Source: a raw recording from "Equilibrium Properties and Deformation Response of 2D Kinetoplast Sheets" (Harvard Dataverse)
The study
The authors film purified kinetoplasts, sheets of thousands of interlocked mitochondrial DNA rings from the trypanosomatid Crithidia fasciculata, one at a time by fluorescence microscopy in microchannels, both at equilibrium and when an electric field drives one into a constriction.

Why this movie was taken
It is one of ten recordings made at equilibrium, to document single kinetoplasts with no field. The sample is cell-free: the object is DNA, not a cell or vesicle. Grey is fluorescence of the DNA dye YOYO-1 (63x/1.4 oil objective). The PDMS channel is 2 µm deep and holds the sheet face-on to the camera; its walls are not visible. The loading voltage was off and no stimulus is recorded. Single panel, 600 frames, 0.08 s apart, 0 to 47.92 s, the first 48 s of a 100 s recording. Each frame averages 4 raw frames taken at 50 frames/s, so faster motion is blurred. Field 17.8 x 9.5 µm, 0.0432 µm per pixel after 4x enlargement (raw 0.173 µm), smoothed; fixed contrast, no registration or bleach correction. Temperature unknown.

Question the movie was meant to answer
With no field applied, do the sheet's position, orientation, outline and internal brightness pattern change over time, and if so how?

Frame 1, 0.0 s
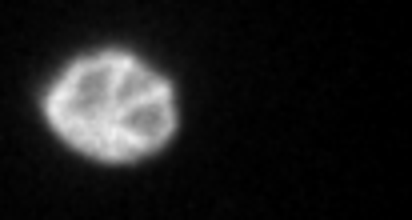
A kinetoplast is the mitochondrial genome of a trypanosomatid, here *Crithidia*, built as a chain-mail sheet. From other work, it holds about 5,000 minicircles of roughly 2.5 kb, each linked to a few neighbours, plus about two dozen larger maxicircles [PMC12604670]. In the cell, proteins pack it into a disc about 1 µm across; maxicircles encode mitochondrial proteins and rRNAs, and minicircles encode most of the guide RNAs for RNA editing. Purified, the network swells as its charged rings repel one another, while topological links keep the rings together. Without enzymes or a field, only thermal forces, perhaps with weak residual flow, should move it. The movie therefore tests whether the sheet drifts, turns, flexes or rearranges its mass.

At this moment the sheet is open and spread, about 6 by 5 µm at half its brightness, far wider than the in-cell disc. YOYO-1 reports DNA per projected area, and it is uneven: a bright border, consistent with the DNA piled up at the edge of isolated *Crithidia* networks [PMC6029474] or with an upturned edge, and bright ridges that meet near the centre and separate three dimmer patches. In free solution these sheets are known to buckle into a cap [PMC12604670], so the ridges are probably folds where that curved sheet is confined by the shallow channel, although locally denser linkage would look similar. The dim patches still fluoresce well above background, so they are thinner-projecting DNA rather than holes. The slightly angular outline suggests ridges reaching the rim at its corners.

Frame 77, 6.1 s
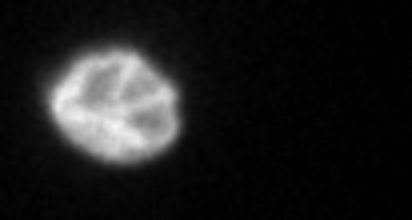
The sheet behaves as a softly fluctuating elastic membrane: it jiggles, rocks and flexes but keeps its folded form. It wanders up to about 0.5 µm and mostly returns, which fits Brownian motion better than steady flow. It also rocks: the ridges and corners turn together by roughly 10° clockwise within 1.4 s, do so again near 4 s, and come most of the way back by 6.1 s. Such quick reversals look thermal, not driven. The outline keeps its corners, and the three dim patches and the ridges between them persist, so this conformation outlasts six seconds.

DNA per projected area still shifts locally, and quickly. The ridge beside the lower dim patch sharpens by 1 s, then fades and returns. From about 2 s, a band shows on and off from the left corner across to that ridge, setting off a moderately bright lower region. A rim spot near the left corner flares near 4 s and has dimmed about half a second later. Because the rings cannot relink without a topoisomerase, these reversible gains probably reflect local tilting, buckling or crowding of the sheet. This favours folds for the changing features, though the lasting ridges could still include fixed denser linkage.

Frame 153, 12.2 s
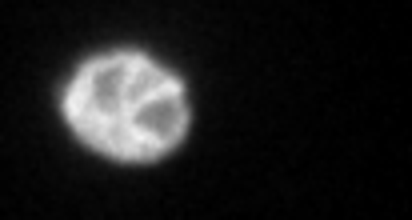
The sheet keeps wandering, rocking and flexing, and its network of ridges changes shape without coming apart. It ends about 0.45 µm to the right, stepping back near 8 and 10 s on the way. One net shift of this size fits Brownian motion, but slow residual flow cannot be excluded. The ridges swing anticlockwise to about 7 s, clockwise to about 9 s and anticlockwise again, netting only about 5°, so the turning still reverses within seconds.

The clearest reshaping comes by 12.2 s: the right-hand ridge becomes brighter and sharper up to its rim corner, the dim patch below it widens, and the outline just above that corner turns slightly inward. Probably the sheet buckles more tightly along this ridge while the neighbouring patch flattens. The bright left rim, strong for most of 7 to 10 s, broadens and dims. The band running inward from it is a single straight line at 7.0 s, is broken about 0.2 s later, returns in part, and is a diffuse lower region by 12.2 s. That band therefore looks like a fold that forms and relaxes in under a second, whereas the three dim patches and main ridges have outlasted 12 s.

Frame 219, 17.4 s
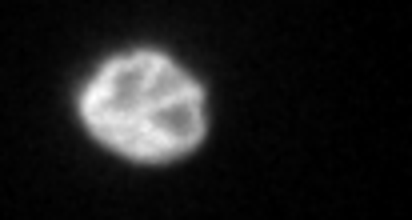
The kinetoplast moves more persistently now, ending about 0.75 µm to the right, with almost every step in that direction, while a dip of about 0.25 µm toward the bottom of the view is reversed. Diffusion could still carry a sheet this large that far, but two rightward intervals in a row make weak residual flow more plausible. The ridges and right-hand corner turn clockwise together by roughly 13–15°, most of it by 14 s, stay there until about 15.5 s and swing almost all the way back by 17.3 s, so the earlier anticlockwise shift was not the start of sustained rotation.

The sheet also reuses a crease. At 13.9–14.8 s, a straight boundary again joins the left rim to the ridge below the right-hand dim patch, then blurs; its return along the same path suggests a preferred fold line, perhaps set by built-in linkage or curvature. A compact bright spot on that ridge peaks near 16.6 s and fades, probably local crowding or tilt. From about 16.6 to 17.4 s the right rim indents below its corner and the adjacent patch narrows, consistent with slight inward buckling of the edge.

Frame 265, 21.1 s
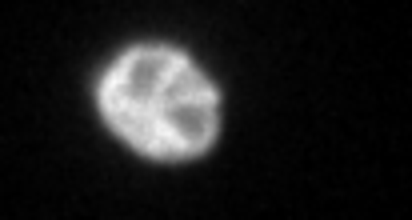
The kinetoplast keeps drifting right, about 0.65 µm in 3.7 s, quickly to 18.1 s, slowly until 20.5 s, then quickly again. A third rightward interval strengthens the case for weak residual flow beneath the Brownian jiggle, while a shift of about 0.4 µm toward the top of the view after 19.4 s looks more like wandering. The sheet turns clockwise by about 10° overall, in two quick steps, within half a second of 17.4 s and again after 20.5 s. The first step involves the right-hand and upper ridges more than the lower one, so some bending probably accompanies the rotation.

The sheet also folds and unfolds near its left rim. At 18.6–19.3 s, bright DNA hooks inward there in brief flickers and at times ends in a compact spot, probably an edge curl or tight pucker. The straight crease to the lower ridge shows at 18.3 s and again around 20 s, each time for a fraction of a second, along the line it used before, which supports a preferred fold line. The right rim indentation has already smoothed out by 17.9 s, so that buckle was reversible and brief. The three dim patches persist.

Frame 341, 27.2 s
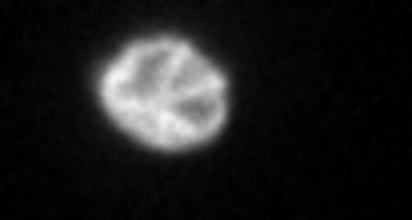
The kinetoplast's rightward drift stalls. It makes almost no net rightward progress until about 25 s, including a small step back near 23 s, then gains only about 0.25 µm, while it creeps about 0.4 µm toward the top of the view. Such uneven steps are expected if Brownian wandering is as large as any slow flow over a few seconds, so a stall of this length neither proves nor rules out a weak bias. The sheet turns a few degrees further clockwise until 24 s; then the right-hand corner, main ridges and straight lower-left edge turn together anticlockwise by about 8°, undoing much of the earlier clockwise turn. Whole-sheet rotation therefore looks like a back-and-forth thermal swing.

The crease from the left rim to the lower ridge flickers: it is sharp at 23.1 s, blurred at 24.2 s, clear again by 24.6 s and once more at 26.2–26.7 s. This recurrence strengthens the preferred-fold reading, though its cause remains unknown. By 27.2 s the upper-left dim patch extends toward the left rim while the lower-right patch narrows, so the sheet probably flattens in one region as it tilts or bunches in another. The three-patch framework survives.

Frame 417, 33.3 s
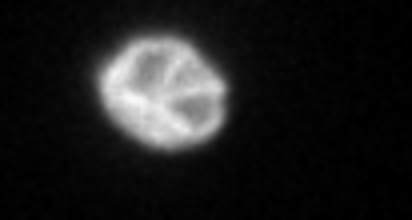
The kinetoplast now wanders about a fixed place: it slips about 0.35 µm left by 30–31 s, then returns with almost no net displacement. This second stall shows that any residual flow is weak enough for Brownian motion to mask for many seconds. The sheet also rocks about 6–7° clockwise by 31 s and mostly back by 33.3 s, with the right-hand and upper ridges moving together and the lower ridge turning less, so slight flexing probably adds to the rotation.

The most telling change is in the right-hand ridge. At 28.2 s it briefly loses about 40% of its contrast, so that the two dim patches beside it nearly merge while the other ridges stay distinct; it has largely recovered within about 0.3 s, weakens again near 28.6 s and is steady from 29 s. Such rapid reversal favours a fold flattening and rebuckling over fixed dense linkage alone. The boundary between those patches is thus a fold that can almost vanish for a moment and then re-form in the same place. The crease from the left rim to the lower ridge is unusually prominent through most of 28–33 s, again along its preferred line, with only momentary gaps.

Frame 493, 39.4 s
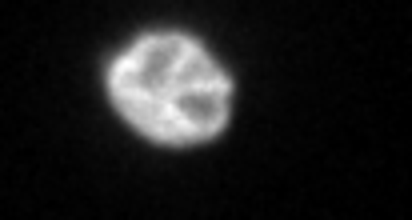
The kinetoplast makes its largest swing so far and then reverses it, as expected of an undriven sheet jostled by thermal forces. From 33.3 to 35.3 s the right-hand, upper and lower ridges all swing anticlockwise by about 13–16°, much of it in the last 0.6 s, so this is mainly whole-sheet rotation with little bending. The swing unwinds by about 17° between 36.8 and 38.3 s, leaving the ridges a few degrees clockwise of where they started. The sheet also steps right, back and right again, netting about 0.4 µm, which Brownian motion with or without a weak flow would allow.

The folds change along with the turn. While the sheet is turned anticlockwise, at 35–37 s, the left-to-lower crease is weak; as it swings back, the crease sharpens and stays strong from about 37.8 s to the end of the interval. From about 36 to 38.5 s the right rim shows its deepest indentation so far below the corner, probably the same reversible edge buckle seen near 17 s. Bright DNA again hooks inward at the upper-left rim near 39 s, resembling the pucker near 19 s, so this edge probably curls repeatedly. The three dim patches remain recognisable.

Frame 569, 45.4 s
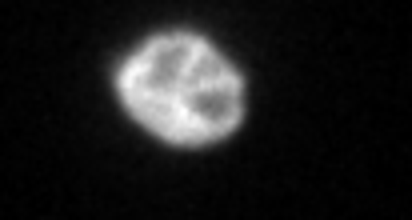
The kinetoplast repeats its rocking motion, swinging anticlockwise and back with little lasting turn, which supports thermal rotation about a mean angle rather than driven spin. From 40.4 to 43 s the sheet swings by about 15°; the right-hand, upper and lower ridges all take part, by roughly 15–20°, so it turns essentially as one body. The swing is undone by 44.7 s, and about 5° of a new anticlockwise turn has begun by 45.4 s. The sheet moves about 0.45 µm right, mostly by 40.4 s, then hovers, so weak flow stays possible but is not shown by this interval alone.

Fold contrast shifts during the swing. As the sheet turns anticlockwise the right-hand ridge brightens, peaking at about 42.7–43.4 s, while the upper ridge loses about 40% of its contrast and the left-to-lower crease weakens near 42–43 s. On the way back the upper ridge recovers, the right-hand ridge dims and the crease sharpens, strongest near 44.8 s. Buckling probably shifts between linked creases, one fold relaxing as another tightens, though tilt could do the same. All three dim patches survive.

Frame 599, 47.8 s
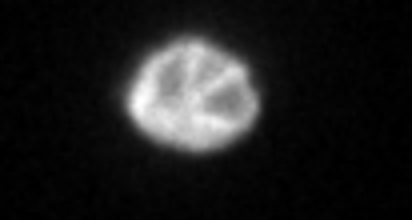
The kinetoplast turns as one body: by 47.8 s the right-hand ridge, upper ridge, lower ridge and bright left-rim patch have all swung anticlockwise by about 20°, at a fairly steady 8° per second. This carries the sheet about 10° past its orientation at the start of the movie. Thermal rotation remains plausible, as in the earlier swings, but no return is visible before the clip ends.

The sheet also moves about 0.45 µm right and 0.3 µm toward the bottom of the view. Its rightward steps have now added up to about 3.5 µm without a lasting return, roughly four times what its own random jiggle would be expected to give in 48 s, so a weak residual flow of about 0.07 µm/s probably biases the Brownian motion. Other undriven kinetoplasts in this dataset also creep by 2–5 µm over the same time.

Its folds change as it turns. The left-to-lower crease shows briefly at 45.8 s and then weakens, as in earlier anticlockwise swings, and the bright central end of the lower ridge dims. The three dim patches survive, so at equilibrium the sheet moves, rotates and flexes around a durable folded shape.

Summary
A kinetoplast is a sheet of interlocked DNA rings. Charge repulsion swells it and permanent links hold it together, so without enzymes or a field it should move and flex only thermally, perhaps with some residual flow.

This sheet stayed open, about 6 by 5 µm, with a bright border and ridges dividing three dimmer patches. It moved rightward in uneven steps, stalling at 21–33 s, and netted about 3.5 µm right and 0.45 µm toward the top of the view. It rocked back and forth by 10–20°, with the ridges turning largely together, from the first seconds onward. A last anticlockwise turn (45–48 s) left it about 10° past its starting angle.

Its folds flickered, mostly losing memory of their contrast within about a second. The left-to-lower crease weakened and sharpened throughout, the right-hand ridge lost about 40% of its contrast at 28.2 s for only about 0.3 s, and the right rim dented slightly near 17 s and most at 36–38 s. The sheet probably buckles repeatedly along preferred lines.

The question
Yes, all four change, but to different extents. Position changes most, as 0.0, 27.2 and 47.8 s show. Orientation varies over a range of nearly 30° with little net turn: the right-hand ridge is nearly level at 39.4 s, tilted at 0.0 s and tilted further at 47.8 s. The outline flexes and dents reversibly, by only a few hundredths of a micrometre once movement is removed, and its area stays constant to within a few per cent. Brightness shifts locally, as at 12.2 and 28.2 s, yet the three-patch pattern recurs to the end.

How it changes is only partly answered. The rightward drift is about four times what its own random motion (roughly 0.008 µm²/s) should give, so a weak bias of about 0.07 µm/s, probably residual flow, is likely; other undriven sheets in the set drift too. Nothing in the movie reports the flow itself, projected brightness cannot fully separate folding from DNA density, and the fastest fluctuations are blurred.

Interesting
1. The sheet remembers its folds. Ridges and a crease fade and return along the same lines, which could reflect uneven linkage or built-in curvature flattened by the channel. Other work places maxicircles at the rim and finds in simulations that they buckle the sheet [PMC12604670]. I am fairly sure of the recurrence, but not its cause. Releasing and reconfining the same sheet, or imaging it in 3D in a deeper channel, would test this.

2. The left rim carries a bright patch in most frames, sometimes hooking inward (near 19 and 39 s). It could be a recurrent edge curl or a denser region, perhaps left from network replication, which adds minicircles at the periphery in living cells. The replication idea is a guess. 3D imaging, plus labelling gapped, newly replicated minicircles, would separate these.

3. Turning and folding seem linked. When the sheet is swung anticlockwise (near 35–37, 43 and 47 s) the left crease is about 20% weaker, and the right-hand ridge tends to be slightly stronger. The swings may therefore be partly shape changes, or one fold may relax as another tightens. My confidence is moderate, from a handful of swings. Tracking sparse fluorescent tags on the DNA would separate rotation from deformation.

